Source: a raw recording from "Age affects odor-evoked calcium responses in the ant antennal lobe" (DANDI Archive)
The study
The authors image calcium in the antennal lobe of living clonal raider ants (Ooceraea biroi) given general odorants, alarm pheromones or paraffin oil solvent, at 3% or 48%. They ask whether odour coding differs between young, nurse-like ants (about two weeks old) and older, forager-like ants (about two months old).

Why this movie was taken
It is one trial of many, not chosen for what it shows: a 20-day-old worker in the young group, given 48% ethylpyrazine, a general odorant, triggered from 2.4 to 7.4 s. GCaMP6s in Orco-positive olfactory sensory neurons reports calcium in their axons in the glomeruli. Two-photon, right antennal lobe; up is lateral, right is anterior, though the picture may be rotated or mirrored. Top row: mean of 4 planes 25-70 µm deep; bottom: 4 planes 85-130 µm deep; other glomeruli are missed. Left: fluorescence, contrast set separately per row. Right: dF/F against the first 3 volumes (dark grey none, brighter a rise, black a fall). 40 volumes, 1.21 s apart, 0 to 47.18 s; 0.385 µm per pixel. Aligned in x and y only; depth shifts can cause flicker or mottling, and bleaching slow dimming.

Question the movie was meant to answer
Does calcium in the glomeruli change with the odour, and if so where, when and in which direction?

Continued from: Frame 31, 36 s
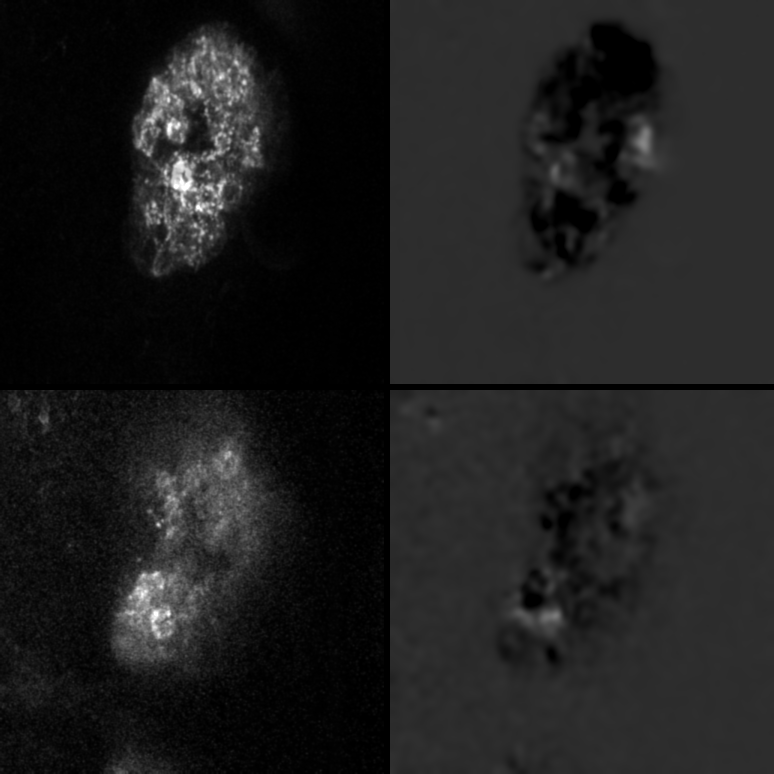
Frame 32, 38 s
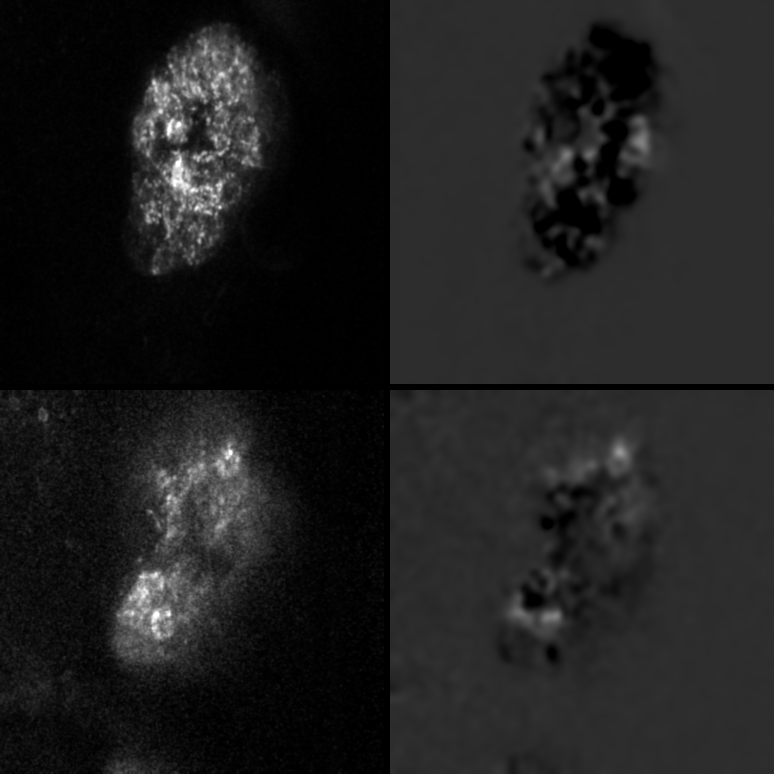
The lobe has probably sprung back in depth within about one volume, ending its fourth excursion. The lateral deep glomerulus regains a compact cluster of bright axons and a clear dF/F rise, with a weaker rise along the lobe's lateral deep margin, as at 27 s. The anatomy reverts too: the compact shallow glomerulus fills in and elongates, the unlabelled gap narrows, and the small profile outside the lobe shrinks to a spot. Some 30 s after the valve closed, renewed ethylpyrazine-driven firing would not explain those outlines.

The recent excursions have been short and the intervals between them longer, as a brief contraction followed by relaxation might produce, though the muscle or haemolymph source stays a guess.

The return is again partial. Rises now break up the falls in the middle of the shallow lobe, but its lateral and medial ends stay well below baseline. The medial ring-shaped glomerulus, nearly 30% above baseline, and the anterior shallow one, about 40%, barely change with the return, so their slow courses remain distinct from the jumping lateral signal and still fit prolonged calcium from the odour.

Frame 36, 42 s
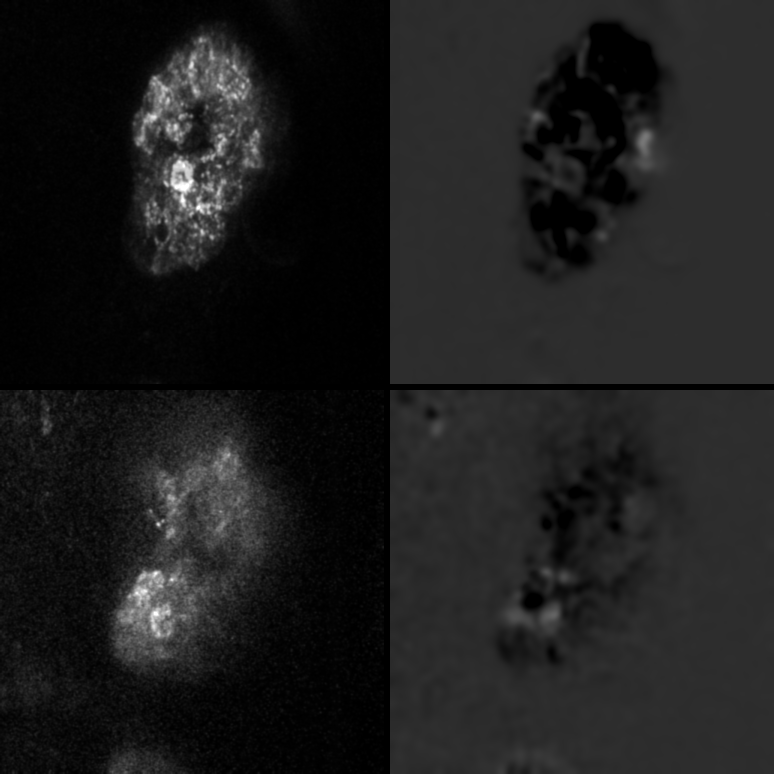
The lobe has probably jumped in depth a fifth time, and the order of events fits one movement caught partway through a volume. The lateral deep glomerulus holds its rise until 40 s, then falls to about baseline at 41 s, while the shallow lobe looks unchanged. The small profile outside the lobe stretches in that same volume, so the tissue was already moving, not just losing calcium. By 42 s the shallow lateral end falls strongly, the compact glomerulus is again cut as a ring, much as at 30 s, and a small unlabelled hole appears toward the medial end. If shallow planes are scanned first, a mid-volume jump would reach the deep planes one volume earlier.

Four jumps now come 5-6 s apart, strengthening the case for a recurrent muscular or haemolymph movement. Some 34 s after the valve closed, the medial ring-shaped glomerulus is within about 20% of baseline, still fading from its plateau, while the anterior shallow one stays nearly 40% above. No new odour-linked response is evident.

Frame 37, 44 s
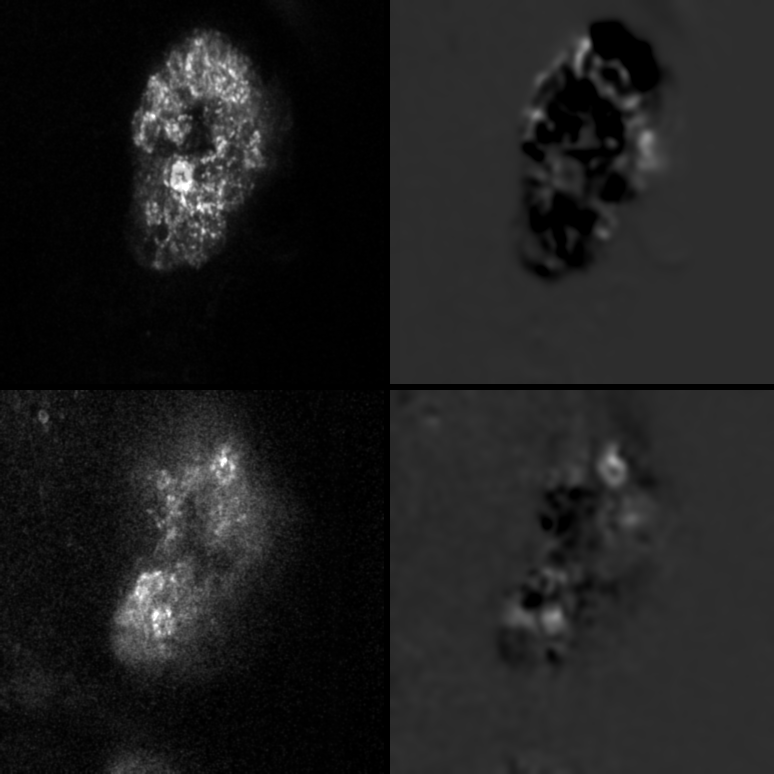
The deep lobe has probably sprung back within one volume, while the shallow lobe remains largely displaced. The lateral deep glomerulus regains its rise, now a clear ring around a dimmer core, which suggests that its sensory axons, like those of the compact shallow glomerulus, are concentrated at the rim. The profile outside the lobe contracts to a small ring. In the shallow planes, however, the compact glomerulus is still cut as a ring and the gap stays wide. Renewed ethylpyrazine-driven firing some 36 s after the valve closed would not explain those changes. A return caught partway through a volume would affect the later-scanned planes first, just as the onset did.

Rises return along the posterior-lateral margin of the shallow lobe and as an arc near its lateral end, but the tip itself and the middle stay well below baseline. The medial ring-shaped glomerulus brightens again between its usual falls, probably because the section has recovered there, and the anterior shallow rise continues; neither shows a fresh odour-linked response.

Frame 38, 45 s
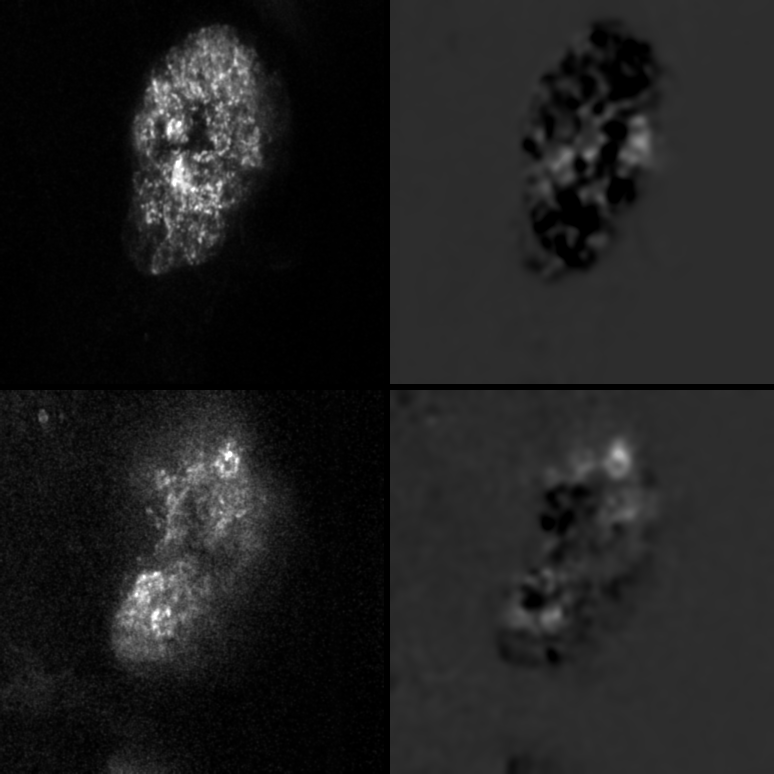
The lobe has probably finished settling back from its fifth excursion. The compact shallow glomerulus changes from a ring to a filled, elongated cluster, its neighbour beside the gap brightens, the small medial hole closes, and the shallow lateral tip fills out as its solid fall breaks into mottling. The lateral deep glomerulus had already regained its rise at 44 s and now changes mainly in shape, brightest toward its lateral edge. The deep planes thus led the shallow ones on the return as well as the onset, which supports a movement caught partway through a volume.

Nearly 38 s after the valve closed, restored sensory firing would not explain these outlines. The medial ring-shaped glomerulus keeps a weaker rise, nearly 30%, and the anterior shallow one stays over 40% above baseline. Both remain on the slow courses they began within a few seconds of the odour, although section changes now add several per cent in either direction.

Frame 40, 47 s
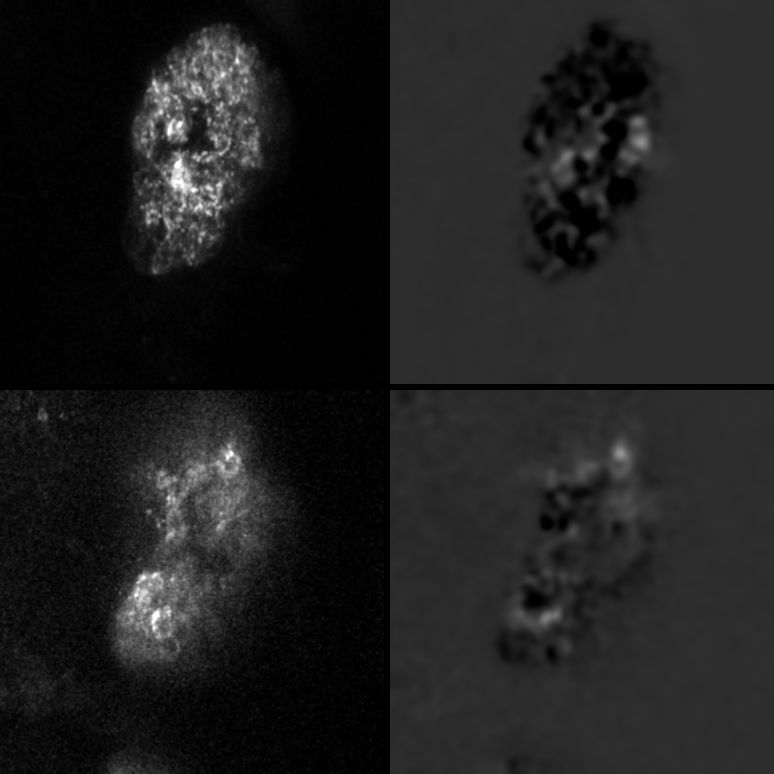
The lobe stays close to its settled position as the trial ends, and no sixth jump is evident. The lateral deep glomerulus keeps its rise, though smaller, and the diffuse rise beside it along the anterior deep margin fades. A jump like that at 41-42 s should have reached the shallow planes by now, but the compact shallow glomerulus stays filled and the gap barely changes. A sixth jump at the earlier 5-6 s spacing would be due about now, so this ending hardly tests that rhythm.

Three glomeruli probably did respond to ethylpyrazine with a calcium rise. The anterior shallow one began at about 6 s and ends still about 40% above baseline; the posterior margin began at about 8 s and was back at baseline by 27 s; the medial ring began at about 10 s and has faded from about 50% to 20%. All three rises recurred in the same ant's second ethylpyrazine trial without jumps, so movement is an unlikely cause, though it may inflate the late tails here. Why the axons stay active so long is open: the odour may linger at the antenna, or firing may outlast it. No odour-driven fall can be separated from displacement and bleaching, and unsampled glomeruli could also have responded.

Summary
Olfactory sensory neurons in the ant's antenna carry odour information to antennal lobe glomeruli, where calcium entering their terminals brightens GCaMP6s. At rest (0 s) the labelled axons form granular neuropil, compact bright glomeruli and a medial deep ring. At 5 s the lobe's outlines changed, so the brain had probably shifted in depth. Calcium then probably rose in three places: a glomerulus at the anterior margin of the shallow lobe from about 6 s, during ethylpyrazine (2.4-7.4 s); the posterior margin from about 8 s; and the medial deep ring from about 10 s. The posterior rise peaked near 25% and was gone by 27 s; the ring plateaued near 50% until about 24 s and faded to 20%; the anterior rise stayed at 40-55%. Further jumps in depth came at about 25, 30, 36 and 41-42 s, each mostly reversed within 1-3 s. A lateral deep glomerulus lost and regained its signal with each, so that signal mainly reports depth. Patchy shallow falls deepened over the trial, probably through slow displacement with some bleaching.

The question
Probably yes: calcium rises in a few glomeruli, starting 3.6-7 s after the trigger and outlasting the odour by many seconds. The main evidence is repetition: in a second ethylpyrazine trial of this ant, with no jumps, the same anterior, posterior and medial sites rose at nearly the same times. Ethanol gave an earlier, broader rise that faded sooner, overlapping some of these sites, so they are not all selective for ethylpyrazine. The lateral deep glomerulus, the most conspicuous rise during the odour, did not brighten in that second trial and is probably movement. No fall can be attributed to the odour. Late tails may include displacement, no solvent trial was compared, and unsampled glomeruli could also respond.

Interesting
1. The axons stay active long after the valve closes. Odour lingering in the airstream or on the antenna could explain this, or prolonged firing, as some Drosophila receptor axons show [PMC5960692]. The glomeruli differ in onset and decay, so delivery alone is not enough. Confidence in a prolonged response is moderate; measuring odour at the antenna while recording from its sensilla would test the cause.

2. The brain makes recurrent movements: the last four jumps come 5-6 s apart, and deep planes sometimes change one volume before shallow ones. Similar jumps occur late in this ant's ethanol trial, so they are not specific to ethylpyrazine. Muscle contraction or haemolymph pumping may drive them. I am fairly confident of movement, but not of rhythm or cause; faster imaging with a calcium-insensitive label and video of the ant would test this.

3. Sensory axons may be concentrated at the glomerular rim: the medial glomerulus is a ring at rest, and compact shallow and lateral deep ones become rings when displaced. This could separate sensory input from a core with other connections, as in honeybees. Confidence is moderate; thin optical sections with synaptic and projection-neuron labels would test it.

